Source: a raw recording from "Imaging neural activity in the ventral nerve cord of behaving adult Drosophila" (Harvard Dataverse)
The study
The authors open the dorsal thorax of tethered adult female flies and image neurons of the nerve cord and neck connective by two-photon microscopy while the fly behaves on an air-supported ball.

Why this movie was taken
It is one whole trial of many, collected to assess the functional properties of Moonwalker Ascending Neurons (MANs), which earlier activation experiments implicated in backward walking. Left: x-z cross-section of the neck connective, MAN > GCaMP6s (cyan, calcium) and tdTomato (red, activity-independent); both together look white. The line labels a dorsal and a ventral pair, but spots are not individually identified and may include other axons. 0.104 µm/px horizontally; vertical is depth, scale unknown. Right: simultaneous infrared side view; computed yellow tint marks pixels that moved during that frame. 300 frames, 0.727 s apart, 0-217.3 s; no air puff detected. Each left image averages 2 scans, smoothed, with fixed contrast and no motion correction; shifts or changes shared by both colours suggest tissue motion. One camera snapshot per frame, so steps and walking direction are not resolved. The fly's left/right is unrecorded.

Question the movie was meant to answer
Does calcium in these axons change as the fly behaves and, if so, with which movements?

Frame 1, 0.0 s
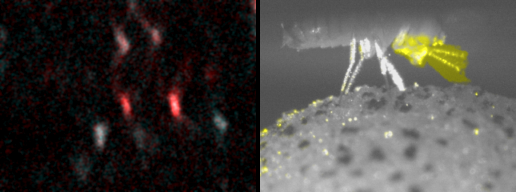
Moonwalker ascending neurons send axons from the ventral nerve cord through the neck to the brain, so they can carry information from circuits that control the legs. Earlier work found that activating them contributes to backward walking, but that does not reveal when they normally fire. In an active axon, spikes open voltage-gated calcium channels, and GCaMP6s brightens and then fades over roughly a second or more. tdTomato in the same axons does not follow calcium, so a GCaMP6s rise without a matching tdTomato rise would point to real activity.

In cross-section, the axons appear as roughly paired spots. A bright middle pair is dominated by tdTomato with little GCaMP6s, consistent with low resting calcium. The flanking lower spots are dimmer, with relatively more GCaMP6s, and the upper pair is intermediate. These ratios could reflect expression or activity, so this frame is only a baseline, and I can't say which spots are the MANs.

The fly is not resting completely. Appendages at one end of the body are moving while several legs stay planted on a ball with only scattered motion marks. That looks more like grooming or an isolated limb movement than vigorous walking. The trial will test whether calcium follows such movements.

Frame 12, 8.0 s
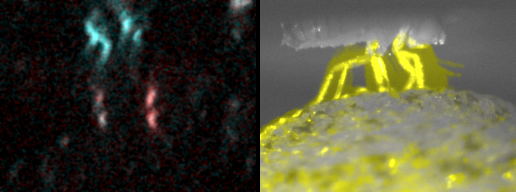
The fly has switched from isolated limb movement to vigorous whole-leg activity, probably walking, and calcium has risen strongly in the upper pair of axons. By 1.5 s several legs and the ball are moving, yet these axons are still dim and dominated by tdTomato. GCaMP6s begins to appear there at 2.9 s, is strong by 4.4 s and stays high through 8.0 s without a matching tdTomato rise. Neck tissue movement bends and shifts the axons, but cannot easily explain such a lasting, selective change in ratio.

Repeated spiking probably keeps calcium channels opening in both axons, with the slow sensor contributing to the lag. They could be carrying a leg-motor or sensory signal, or a broader arousal signal, to the brain. The middle pair responds too, more gently: both axons gain roughly two- to threefold in GCaMP6s relative to tdTomato, against at least fivefold above, and stay tdTomato-dominated. The strong response is therefore not shared by all labelled axons. One bout cannot identify the relevant movement, nor show whether the fly is walking backward.

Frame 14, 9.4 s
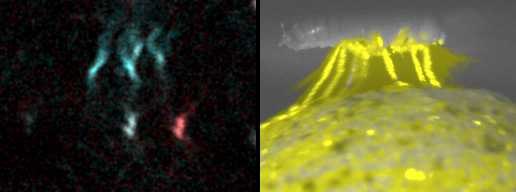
The upper axons stay in a high-calcium state as the fly keeps moving its legs vigorously, so their activity outlasts any single step. They still show far more GCaMP6s than tdTomato at 9.4 s, when motion spreads across all the legs and much of the ball. Their dimmer, blurred look then doesn't establish a calcium fall, because the neck is moving. The third upper spot is probably not a newly active axon: two scans of a shifting pair would give overlapping copies.

Calcium also appears to have risen in one axon of the middle pair. Its tdTomato-tinged signal at 8.0 s becomes richer in GCaMP6s by 8.7 s and stays so at 9.4 s, while its partner remains dominated by tdTomato. Motion shared by the pair doesn't readily explain this one-sided change. It could reflect asymmetric leg signals, perhaps during a turn, but turning isn't resolved here, and repetition is needed.

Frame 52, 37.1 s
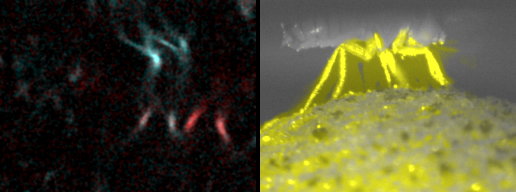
The upper axons lose and then regain most of their calcium signal within this half-minute, although the fly keeps moving its legs through the whole fall. GCaMP6s far exceeds tdTomato for most of 10-26 s, both in vigorous movement (13.8, 18.9 s) and when the ball slows (23.3 s). It then fades from about 27 s, is close to tdTomato by 29.1 s and falls below it at 30.5-31.2 s, with the legs and ball still moving. tdTomato remains in the same axons, so spiking has probably slowed for several seconds, letting calcium clear. Leg movement alone therefore doesn't keep them active; walking direction, posture or internal state may matter.

Calcium returns by 32.7 s as the ball slows, and is still high at 33.4-34.1 s, when the fly stands and moves mainly a hind leg, perhaps grooming. Slow sensor decay could explain a lingering signal but not this rise, so spiking probably resumed as the movement was ending.

The middle axon that gained GCaMP6s has drifted back to tdTomato dominance by about 22-31 s, so its rise was temporary. By 37.1 s it is again the richer of the two. The pair then appears doubled, each copy keeping roughly its own ratio, as expected when the neck shifts between scans, not when new axons activate.

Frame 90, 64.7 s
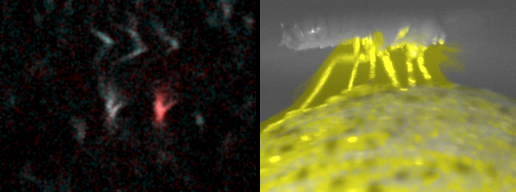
The upper axons hold high calcium for about 20 s, then fall twice late in this interval although the fly is moving vigorously. GCaMP6s dominates from 37.8 to about 57 s. The fly moves its legs and the ball for most of that time: its clearest pauses, at 46.5 and 48.0 s, last about a frame each. At 46.5 s probably the forelegs are lifted and moving, as in grooming. High calcium in such short pauses needs no grooming-related spiking, because the slow sensor would still be reporting the movement just before.

By 60.3 s their GCaMP6s is only slightly above tdTomato, with the legs and ball moving. It recovers fully by 62.5 s, after a brief easing of the ball at 61.0 s, and falls again by 64.0-64.7 s in renewed whole-leg movement. Neck motion smears both signals but doesn't readily explain the changed ratio, so spiking has probably slowed each time. These axons may follow particular movements or an internal state rather than activity in general.

The usually paler middle axon behaves in the opposite way here: it is tdTomato-dominated at 61.8-62.5 s, when the upper axons are high, and whitens by 64.0-64.7 s as they fall. Its partner stays tdTomato-dominated.

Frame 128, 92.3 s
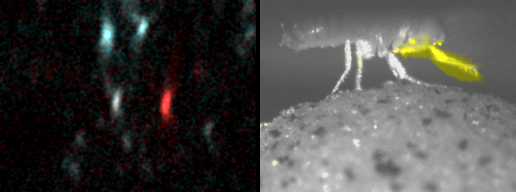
The upper axons go nearly silent during several seconds of unbroken whole-leg movement, then switch back on within about a second as the movement eases. Their GCaMP6s drops to the level of tdTomato by 68.3 s and to about a third of it by 72.7 s, while tdTomato persists and the legs and nearly the whole ball move in every frame. With no pause to blame, spiking has probably slowed during the movement itself. They are still low at 73.4 s, but GCaMP6s clearly dominates by 74.1 s as the ball slows, so spiking has resumed abruptly.

Whole-leg movement with strong ball motion accompanies low calcium at 69-73 s but high calcium at 78.5 and 82.9 s. Movement amount therefore doesn't set the signal; walking direction, posture or internal state might. Calcium is also high when the fly stands briefly, at 86.5 s and again at 91.6-92.3 s with the forelegs off the ball, probably rubbing. These stops last about 1.5 s or less so far and follow leg movement, so slow decay is enough to explain them.

The paler middle axon does the reverse: it becomes GCaMP6s-rich from 66 s and stays so through about 72 s while the upper axons are falling. It is tdTomato-tinged at 87.9 s and whiter at 92.3 s, so it probably carries a separate signal. Its partner stays mostly tdTomato-dominated.

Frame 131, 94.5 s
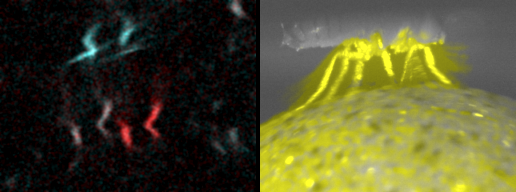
The fly breaks off its probable foreleg rubbing and bursts into whole-leg movement, probably walking, and the upper axons' ebbing calcium recovers. At 93.0 s the other legs are still planted and the ball is still, and GCaMP6s there, about 1.8 times tdTomato at 92.3 s, is down to about 1.3 times. By 93.8 s all the visible legs and the ball are moving, and at 94.5 s GCaMP6s again clearly dominates, at about twice tdTomato. This suggests that calcium ebbs during the grooming lull and renewed spiking tops it up as the legs engage, which favours slow decay over grooming-related spiking as the reason calcium was high a moment earlier. It is a single short lull, though, and neck motion makes the recovery hard to time exactly.

That motion, which accompanies the leg movement, bends and duplicates all the axons in both markers, so the extra segments are not new activity. The middle pair's copies keep their asymmetry: one axon stays strongly tdTomato-dominated, and its paler partner shows no clear calcium rise in this first second or so of movement.

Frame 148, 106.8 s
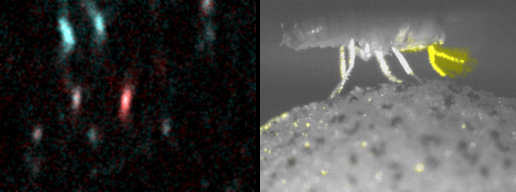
The upper axons keep their calcium high as the fly continues vigorous whole-leg movement for about ten seconds, then switches to probable foreleg rubbing. All visible legs move from 96.7 to 105.4 s, with ball motion varying, yet GCaMP6s dominates tdTomato throughout. Sustained or repeated spiking probably maintains it. The slightly paler look at 102.5-103.1 s soon passes and comes while the neck is bending the axons, so it isn't good evidence of a pause.

By 106.8 s the ball is nearly still, the other legs are planted and only the forelegs move, off the ball. Calcium is still high, but whole-leg movement was visible just 1.5 s earlier, so slow decay explains this as well as grooming-related spiking.

The paler middle axon is tdTomato-tinged at 100.3 s and whiter at 106.8 s, perhaps a small calcium rise, whereas its partner remains tdTomato-dominated. The pale-red middle spot at 104.7 s is probably overlapping copies of the two axons, since the neck shift roughly matches their spacing.

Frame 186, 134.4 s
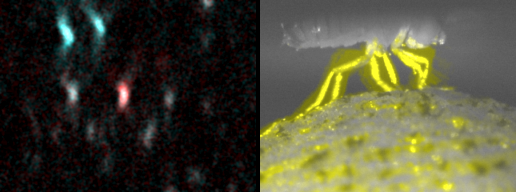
The upper axons start losing calcium while the fly is still moving all its legs, lose almost all of it while it grooms, and regain it when the legs engage again. GCaMP6s is high during vigorous movement at 111.2-112.7 s, then fades to the level of tdTomato by 115.6 s, although the legs and ball keep moving. The fly stops only at 116.3 s, when the forelegs and head region alone move; by 120.6 s GCaMP6s is under a third of tdTomato, as low as at any time so far. Other labelled spots keep their GCaMP6s, so this isn't a general loss of detection. Spiking has probably slowed about 3 s before the stop and stayed low. Whole-leg movement returns at 122.1 s, the signal is already back near tdTomato then, and GCaMP6s dominates from 122.8 s through 134.4 s.

Grooming therefore doesn't drive these axons, and slow decay explains the high calcium in earlier, shorter stops. But because calcium fell before the fly stopped, as it also did in mid-movement at 68-73 s, walking doesn't always hold it up either. These axons may mark the start, or a particular kind, of leg activity.

Both middle axons also become strongly tdTomato-dominated during this lull and recover over the following seconds, the paler one further. The middle pair may therefore share a weaker version of this signal.

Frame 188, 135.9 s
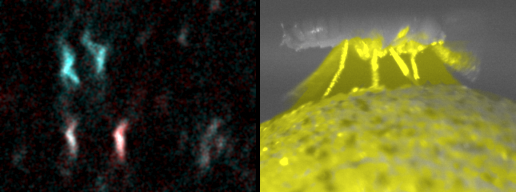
The fly's movement becomes more forceful within about 1.5 s, but the upper axons show no matching extra rise in calcium. At 134.4 s the legs are moving with patchy ball motion; by 135.9 s they are widely displaced, a limb reaches out past the head end and nearly the whole ball moves. GCaMP6s still dominates tdTomato in both upper axons, so they remain active or recently active. Either their spiking doesn't scale with vigor, or the slow sensor has not yet reported a change or is near its ceiling.

The four GCaMP6s-rich spots at 135.2 s are almost certainly two axons caught at two neck positions, since partners shift and bend together and two spots remain at 135.9 s. The leg effort probably tugs the neck tissue. The middle pair is bent the same way in both markers and keeps its asymmetry, with no clear calcium response to this burst.

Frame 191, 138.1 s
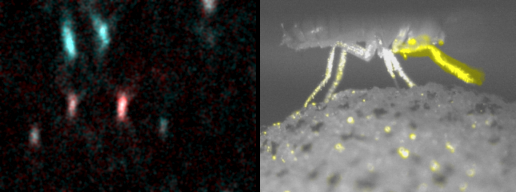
The fly ends its forceful burst of whole-leg movement and starts probable foreleg rubbing, while the upper axons stay high in calcium. The legs and ball are still moving at 136.6 s, but by 137.4 s the ball has slowed and a foreleg sweeps ahead of the head. At 138.1 s the other legs are planted, and only the forelegs and head region move strongly. GCaMP6s still far exceeds tdTomato in both upper axons, as expected if the slow sensor is reporting spiking from the burst just ended; continued spiking would look the same this early. If the signal is tied to walking, it should fade as the lull continues.

The axons, doubled at 136.6 s, return to single, compact spots as the legs settle, supporting the idea that leg effort displaces the neck. The paler middle axon is more tdTomato-tinged than at 137.4 s, perhaps an early calcium fall, but the change is small and recent neck motion makes it uncertain.

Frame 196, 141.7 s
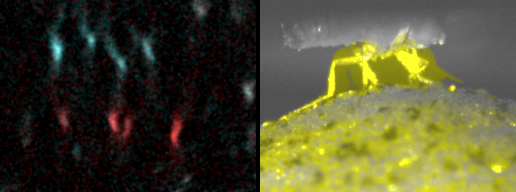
The upper axons lose much of their calcium during about 2 s of probable foreleg rubbing, then regain it when the whole-leg movement resumes. With the other legs planted and the ball still, GCaMP6s fades steadily from 138.1 s and is close to tdTomato by 140.3 s, while tdTomato doesn't fade with it. This is the decline expected if grooming doesn't drive these axons and the sensor is just decaying after walking; here the lull is short and closely sampled, so the case is stronger than before.

At 141.0 s all visible legs and the ball move, and GCaMP6s begins to outweigh tdTomato; by 141.7 s it clearly dominates. Renewed spiking therefore probably starts close to movement onset, though this timing can't show whether it leads or follows the legs.

Both middle axons also lose GCaMP6s during the lull, but stay tdTomato-dominated at 141.7 s, so their recovery is slower, weaker or absent. The extra spots in both pairs are again copies from neck displacement.

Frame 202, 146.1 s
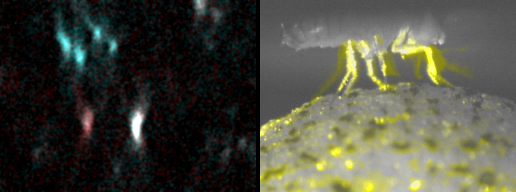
The middle pair now shows a delayed calcium response, and its balance flips: the rise is strongest in the axon that has usually been the redder of the two. All visible legs keep moving vigorously from 141.7 to 145.4 s, and GCaMP6s dominates tdTomato in both upper axons throughout, so their spiking probably continues. Both middle axons are strongly tdTomato-dominated until about 143.2 s and gain some GCaMP6s by 143.9 s. The usually redder one then overtakes its partner and is nearly white by 146.1 s, while the usually paler one stays tdTomato-dominated. Settling neck tissue concentrates both markers and the white spot is partly saturated, but the progressive, unequal ratio change suggests real calcium entry.

The middle pair's recovery was therefore slow, not absent. Because the order of the two axons has reversed, the imbalance seen for most of the trial cannot come from fixed expression alone; each axon probably carries a partly separate signal. The responding axon may need sustained leg activity to build up calcium, or may report posture, turning or slowing. Its signal is strongest as leg and ball motion ease at 146.1 s, but the rise began during vigorous movement, so slowing alone cannot have triggered it.

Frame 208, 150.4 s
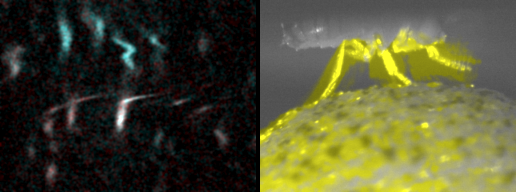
The usually redder middle axon reaches its clearest high-calcium state of the trial so far as the fly goes from a brief easing of movement into forceful whole-leg activity. GCaMP6s already slightly outweighs tdTomato there at 146.8 s, before nearly the whole ball starts moving at 147.5 s, and does so most clearly at 148.3 s. The axon is no longer near-white in both markers, so saturation is a weaker objection and real calcium entry more convincing.

Because calcium stays high as movement intensifies, slowing is a poor explanation. Spiking that builds over sustained leg activity fits better, perhaps as a postural, load or turning signal. By 150.4 s the ratio has slipped back toward tdTomato although the legs, including an outstretched foreleg, still move vigorously; calcium may be ebbing, but neck motion makes one frame weak evidence.

Its usually paler partner stays tdTomato-dominated through most of this, so the response is one-sided, now on the opposite axon from earlier in the trial. The upper axons stay high throughout, and their changing number of spots reflects neck displacement.

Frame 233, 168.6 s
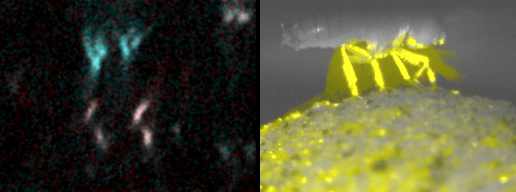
The upper axons again lose most of their calcium signal in the middle of unbroken whole-leg movement, and then recover. GCaMP6s dominates at 153.3 s, is close to tdTomato by 155.5 s and drops below it at 157.0-157.7 s, with the legs and nearly the whole ball moving in every frame. It is back above tdTomato by 159.1 s, as ball motion begins to ease, and dominates through 168.6 s, including a one-frame stop at 160.6 s. No pause precedes this dip, so spiking has probably slowed during the movement itself, as at 28-31 and 68-73 s. A signal for any whole-leg movement, or for general arousal, would not be expected to behave this way. A signal for one kind of walking, or for changes between kinds, could.

The usually redder middle axon has lost its high-calcium state by about 155 s, so its rise was temporary, and both middle axons are then tdTomato-tinged. At 165.7 s the usually paler one looks slightly the richer again, as it did for most of the trial, and by 168.6 s the two are nearly alike. The large reversal near 148 s has faded, which fits partly separate, changing signals rather than a fixed difference in expression.

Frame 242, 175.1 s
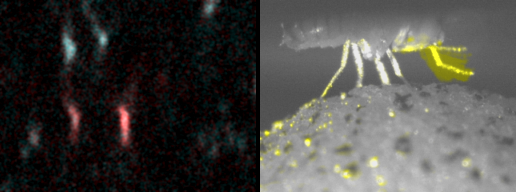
The upper axons lose most of their calcium while the fly is still moving its legs, just before it stops and begins probable foreleg rubbing. GCaMP6s strongly dominates tdTomato from 168.6 to about 170 s, then fades step by step over the next 3 s and is close to tdTomato at 173.0-173.7 s, while the legs and ball are still moving. Neck displacement spreads the axons then, but the fall is progressive and tdTomato does not fall with it, so spiking probably slowed before the stop. By 174.4 s the ball is nearly still, with the other legs planted and the forelegs moving ahead of the head. At 174.4-175.1 s GCaMP6s is slightly above tdTomato, so there is no sign that grooming drives these axons strongly.

As before the stop at 116 s, calcium therefore falls ahead of the change in behaviour. These axons may stop reporting, or helping to sustain, a kind of leg activity shortly before the fly gives it up; a change of gait in the last seconds of the bout could do the same.

Both middle axons turn more tdTomato-dominated between 174.4 and 175.1 s, with the neck fairly settled, which supports a shared calcium fall in the lull. The two stay nearly matched, so neither has clearly regained the lead.

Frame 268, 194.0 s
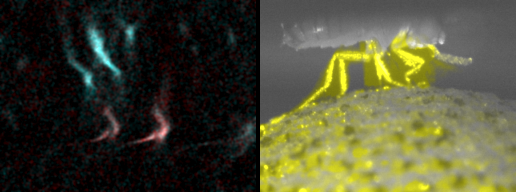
The upper axons regain high calcium as grooming gives way to vigorous whole-leg movement, but their signal then dips while that movement continues. They sink slightly below tdTomato by 176.7 s with the legs planted, and GCaMP6s dominates again by 178.1 s, within a second of the legs re-engaging at 177.4 s. It stays high to about 185 s, falls steadily to near balance with tdTomato at 187.5 s, and dominates again from 189.0 s.

The legs and ball move strongly in every frame of this dip, so a rest doesn't explain it. Both middle axons lost GCaMP6s in previous lulls, yet here they stay relatively rich in it at 187.5 s. That favours a selective drop in upper-axon spiking, perhaps with walking direction or posture.

The middle pair again responds late: both are tdTomato-dominated at 178.1 s and whiter by 184.6 s. Their balance also changes, with the redder axon at 181.7 s becoming the whiter at 191.1 s. Saturation exaggerates this, but fixed expression alone cannot explain the imbalance, which again points to partly separate signals.

By 194.0 s the legs are in a new, bent posture and all the axons are strongly displaced, so their new shapes aren't activity.

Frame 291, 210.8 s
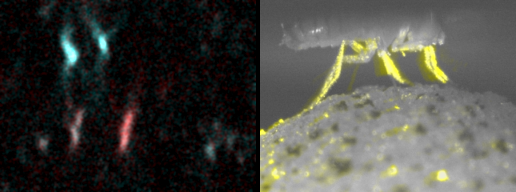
The upper axons pass through another full cycle of calcium loss and recovery as the fly stops whole-leg movement, probably rubs its forelegs, and then engages its legs again. GCaMP6s still dominates at 197.0 s, when all visible legs and nearly the whole ball move, but is already weakening by 198.4 s, before the fly stops. With the other legs planted from 199.9 s it is close to tdTomato by 201-202 s and under half of it by 204.2 s, where it stays until 207.1 s. Other spots keep their GCaMP6s, so spiking has probably slowed and calcium cleared. The legs and ball are moving again at 207.9 s; GCaMP6s leads tdTomato by 208.6 s and is strong at 210.1-210.8 s.

The middle axons also become tdTomato-dominated in the lull, then recover unequally. The usually redder one brightens in GCaMP6s at 206.4-207.1 s, while the middle and hind legs are still planted and only foreleg and head-region movement is visible. Its rise therefore precedes whole-leg movement by about 1.5 s, so stepping cannot have caused it; it may reflect that local movement or preparation to walk. Its partner recovers only after the legs engage and is the whiter by 210.8 s. This reversal strengthens the case for separate signals, and shows that the middle response isn't always later than the upper one.

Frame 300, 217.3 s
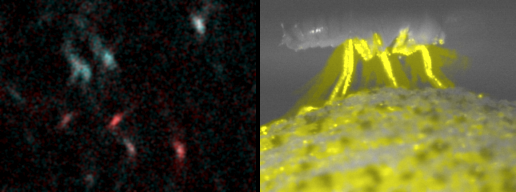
The upper axons end the trial with falling calcium, even though the fly has gone back to forceful whole-leg movement. During probable foreleg rubbing at 212.2-214.4 s, with the other legs mostly planted, GCaMP6s ebbs from over twice to about 1.5 times tdTomato, as expected from a slow sensor after leg movement. It recovers at once, to about twice tdTomato, when the legs re-engage at 215.1 s, then drops again to about 1.4 times by 217.3 s although all visible legs and nearly the whole ball are moving. Neck displacement duplicates and dims the axons, but doesn't readily explain the ratio, so spiking has probably slowed again within this bout.

The paler middle axon loses GCaMP6s during the lull and regains some by 215.1 s, while its partner stays tdTomato-dominated, again suggesting partly separate signals.

Across the trial, upper-axon calcium rises when the legs re-engage and fades in grooming-like lulls, but it also falls repeatedly during seconds of unbroken whole-leg movement. A plain walking or arousal signal therefore doesn't fit well; a signal for one kind of leg activity, or for changes in it, fits better. In other recordings from Moonwalker ascending neurons, pushing on the ball and backward walking were encoded more prominently than forward walking (PMC10076225). That could explain the pattern, but direction isn't resolved here.

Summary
Moonwalker ascending neurons carry signals from nerve-cord leg circuits toward the brain. Spiking admits calcium and brightens GCaMP6s, while tdTomato helps separate this from neck motion. The upper axons begin with little calcium (0.0 s), become active within seconds of whole-leg movement starting (2.9-4.4 s), and are high for most of the trial. When the fly probably rubs its forelegs with its other legs planted, their calcium fades, falling to or below tdTomato in the longer lulls (116-121, 138-140, 174-177 and 200-207 s), and returns within about a second of the legs re-engaging (122.1, 141.0, 177.4 and 207.9 s). High calcium in short stops (46.5, 86.5, 92.3 s) is residue the slow sensor can explain. Calcium also falls during unbroken, vigorous whole-leg movement, at 27-31, 64-73, 154-158 and 185-188 s, and starts to fall before the stops at 116, 174 and 200 s. The middle pair shows weaker and unequal changes: one axon is the richer for most of the trial, but the other leads at 146-150 s and again at 206-209 s. Leg effort shifts, bends and duplicates all the axons, in both markers.

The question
The movie answers this partly. Calcium in the upper axons clearly changes with behaviour, because GCaMP6s rises and falls without matching tdTomato changes. It rises when the legs engage (best seen at 1.5-4.4, 141.0-141.7 and 207.9-210.8 s) and isn't driven by probable grooming. But whole-leg movement is not enough: at 72.7 s GCaMP6s is about a third of tdTomato after several seconds of movement with no pause, then recovers within a second as the movement eases. Calcium was low in about 30% of frames that followed some 2 s of unbroken vigorous leg movement, but in only 4% of those in more broken movement. Another trial of the same fly shows the same fall, at 77-84 s of that trial, ending as the fly slows. A plain walking or arousal signal is therefore less likely than a signal for one kind of leg activity or for changes in it. Other recordings from these neurons found more prominent encoding of ball pushing and backward walking than of forward walking (PMC10076225), which could explain the pattern. Walking direction isn't resolved here, so that is untested, and I can't say which spots are the MANs.

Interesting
1. Both upper axons rise and fall almost identically, yet switch off during some vigorous movement. One explanation is that the fly is then walking steadily forward, while pushing, reversing or changing gait drives them. I'm confident of the dips and that no rest visible at this sampling causes them, and unsure of the cause. On average the forelegs reach less far ahead in the dips, a hint that the gait differs. Fast video with ball tracking would test this.

2. The middle axons differ, and their balance reverses clearly (146-150 and 206-209 s). Each may carry partly separate, perhaps side-specific, signals; in another pair of ascending neurons, left-right differences follow turning (PMC10076225). Near 207 s one axon rises about 1.5 s before whole-leg movement. I'm confident they change separately and unsure why. Motion-corrected ratios compared with turning and each leg's movement would test it, as would single-neuron labelling.

3. The neck connective is displaced during leg effort and moves less in lulls: typical frame-to-frame sideways shifts are about 0.8 µm and 0.3 µm. Muscle pull or body-fluid pressure could move it. I'm fairly confident of the association, not the mechanism. Tracking tdTomato position alongside leg and neck movements, with and without the legs immobilised, would separate these causes.

